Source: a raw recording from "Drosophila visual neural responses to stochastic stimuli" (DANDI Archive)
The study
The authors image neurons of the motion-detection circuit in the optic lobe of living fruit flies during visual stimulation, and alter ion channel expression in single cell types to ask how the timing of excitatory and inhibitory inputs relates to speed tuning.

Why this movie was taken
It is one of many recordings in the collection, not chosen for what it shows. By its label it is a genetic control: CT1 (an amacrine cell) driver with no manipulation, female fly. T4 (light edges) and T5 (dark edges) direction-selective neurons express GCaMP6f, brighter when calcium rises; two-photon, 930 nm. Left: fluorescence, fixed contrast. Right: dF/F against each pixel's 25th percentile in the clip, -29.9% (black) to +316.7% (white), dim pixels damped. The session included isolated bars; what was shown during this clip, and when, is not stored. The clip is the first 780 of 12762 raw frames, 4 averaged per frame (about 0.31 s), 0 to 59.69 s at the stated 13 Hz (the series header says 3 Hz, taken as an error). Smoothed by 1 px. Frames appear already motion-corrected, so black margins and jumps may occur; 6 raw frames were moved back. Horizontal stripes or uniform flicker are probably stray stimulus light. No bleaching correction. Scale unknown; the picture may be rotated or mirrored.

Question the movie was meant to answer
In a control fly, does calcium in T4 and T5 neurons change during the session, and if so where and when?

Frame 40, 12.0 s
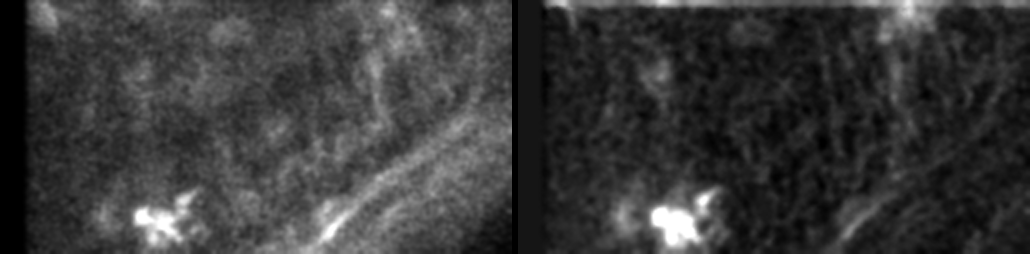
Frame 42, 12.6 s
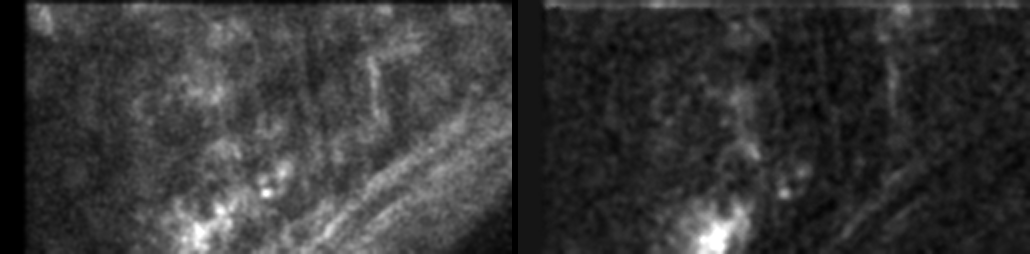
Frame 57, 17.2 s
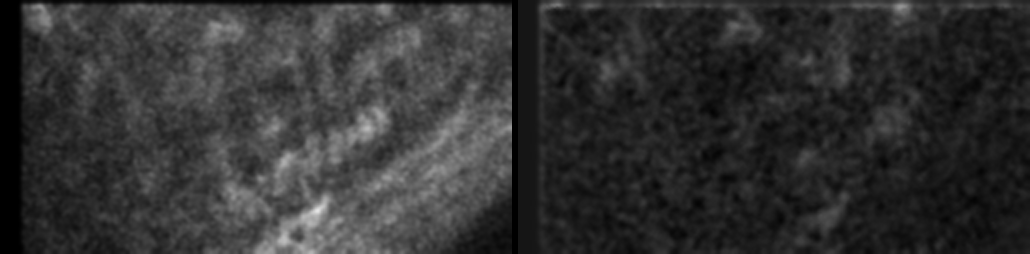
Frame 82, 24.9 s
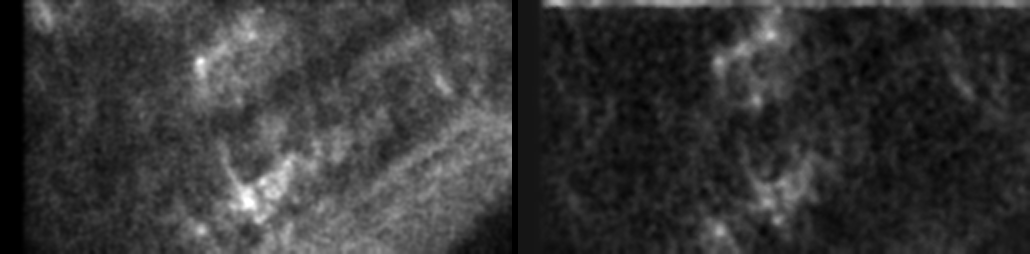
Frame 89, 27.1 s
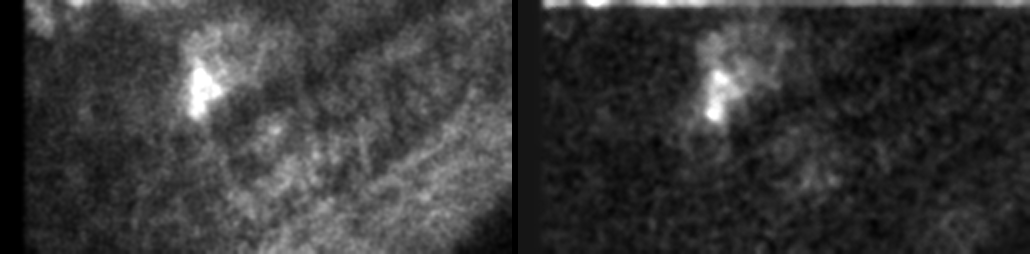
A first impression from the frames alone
Opposite-running calcium sequences recruit strips at different distances from the band. Seen: at the same position along the band, the brightest neurites lie farther from it when activity runs away from the band (33.8-34.2 s, 46.5 s chain) than when it runs toward it (12.6 s, 24.9 s cluster). Known: T4/T5 subtypes with opposite preferred directions end in adjacent lobula plate layers. Inference: the two strips may be two direction layers seen edge-on, so this one unlabelled recording may hold an internal direction map. The overlap at the 45.8 s loop, which reaches the band margin, means the separation is incomplete.

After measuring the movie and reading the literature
Opposite motion waves use two neighbouring strips
In a fly's motion-detecting nerve endings, two calcium waves running one way along a row lit one strip and two running the other way lit a strip about 15 to 20 pixels away, as expected if neighbouring layers prefer opposite directions of motion.

T4 and T5 cells each prefer one of four directions of motion, and their axons end in one of four lobula plate layers; adjacent layers represent opposite directions. The first reader suspected that this layering shows in an unlabelled recording. The decisive tests, matching to the stimulus log and subtype drivers, cannot be run here. What can be measured fits in this fly, but not in every fly.

Four waves of calcium run along the row of neurites, two from left to right and two from right to left (4 of 4 clear). At matched positions the right-to-left waves lie 13-19 pixels farther from the band, in 41 of 43 bins; waves of the same direction differ on average by 1-2.5 pixels. A second measure gives 16-21.5 against 2-3 pixels, and 15-19.5 without registration. Frame shifts are about 1 pixel, and the texture of the band stays close to its quiet value during the waves, so drift or a large focus jump is unlikely.

The separation is incomplete. The strips merge at the far left, and one cluster near the band answers all four waves almost equally, while the far strip answers mainly right-to-left ones.

Bursts fall near the same frames in six of six flies, so a shared stimulus is the likely cause. The two-strip arrangement is clear in two of the five other flies, with offsets of 14-24 pixels and the same image order and travel directions, and partial in a third, at 6-11 pixels with one wave of unclear travel. Two flies lack it. In one of these the maps for opposite waves were the most alike, and in the other same-direction waves were farther apart than opposite ones. A different imaging plane could explain this, but that is untested. One of the two clear flies is a control and the other has CT1 knock-down, too few to say anything about the manipulation.

The best explanation (about 0.8) is objects moving in opposite screen directions, with two oppositely tuned layers of terminals answering as retinotopic waves. Direction-dependent strips are seen; layer identity, stimulus and edge polarity are inferred. Two compartments, or a stimulus that differed in more than direction, remain rivals.

This is textbook organisation. Direction-specific sublayers of T4/T5 terminals have been imaged and reviewed, and another study begins T4/T5 recordings with edges in four directions. The source paper could not be opened, and the record does not mention layers. The finding is real in this movie and useful for orientation, but not new.

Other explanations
(1) Two compartments or neuropils (for example dendrites and axons) instead of two lobula plate layers: about 0.1. Anatomy is unlabelled, and a separate upper region is active with the sweep at frames 111-112. The strips are adjacent, parallel and exchange with direction, which favours layers.
(2) Stimulus height, speed or polarity differing between the two directions: about 0.07. Cannot be excluded without the log. Two sweeps per direction agree within 1-3 px in the main movie, but they could share that other property.
(3) Motion or focus change: about 0.03. Offset survives without registration. Band texture during sweeps correlates 0.68-0.87 with the median image, against 0.82 +/- 0.09 in quiet frames, so a large focus jump is unlikely; a small axial shift is not excluded. Band brightness did rise in the first sweep (108-118 against 102.6, SD 3.3).
(4) Spontaneous waves: below 0.01, because timing is shared in 6 of 6 flies.
Projection, averaging and excerpting: there is no projection. Averaging four raw frames blurs a moving wave along its path, not across the row, and cannot by itself put opposite waves in different strips; my maxima over each sweep merge successive positions, so they were compared at matched position. The right-hand dF/F panel was not used. The excerpt (780 of 12762 raw frames) limits the sample to two sweeps per direction.

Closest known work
Nearest: PMC5047565 (opened, passages). T4/T5 terminals imaged with GCaMP5; each cardinal direction activates specific lobula plate sublayers. Same: strip depends on direction. Differs: known gratings and pooled responses; here travelling waves, unknown stimulus. Nothing is left as new except possibly the near-band cluster.
PMC7069908 (opened, passages): review; Maisak et al. 2013 found a different direction in each layer, and adjacent layers represent opposite directions. Same inference; differs in known stimuli and anatomy.
PMC13211874 (opened, passages): T4/T5 recordings always begin with ON and OFF edges in four directions to select terminals. Suggests what our opening sweeps may be; another study.
PMC10522332 (opened, passages): T4/T5 regions sorted by light versus dark edges; the passages read do not give a layer layout.
PMC8371135 (opened, passages): nothing on this layout in the passages read. Others were seen as search results only.

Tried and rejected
Not runnable: alignment to the stimulus log, subtype drivers, a per-pixel preferred direction from many trials, direct axial-motion correction.
Measurements against the reading: 15982801 has the most similar maps for opposite sweeps (E1-E3 r 0.52), direction-index r 0.16 (p 0.27), control pairing 0.39 against 0.15 and -0.26, and no column offset (E1-E3 -2.3 px, SD 12.3). 15983423 has a direction index above null (r 0.59), but opposite-direction offset 1.6 and 8.8 px against same-direction 7.0 and 16.8. Whole-field direction index was barely above null in 15982691 (0.28 against 0.26, sign agreement 0.50, chance) and below it in 15982194 (0.28 against 0.31). Same-direction offsets reach 3.9 and -6.3 px in 15982691; its E2-E4 has SD 9.4, and 15982194 E2-E4 is positive in only 67% of columns.
Row outlines in checks were drawn by me after seeing the maps; a check and the whole-field index do not use them.
Whole-field plane fits of peak time were poor for main sweeps 1-3 (R2 0.40, 0.45, 0.08; sweep 4 0.94) because other regions and later blobs enter; row-restricted timing replaced them. Peak-pixel distance splits the middle of the row but is noisy at both ends. Frames from 186 on gave no usable fifth sweep in these two regions of the main movie (0.03, 0.11).

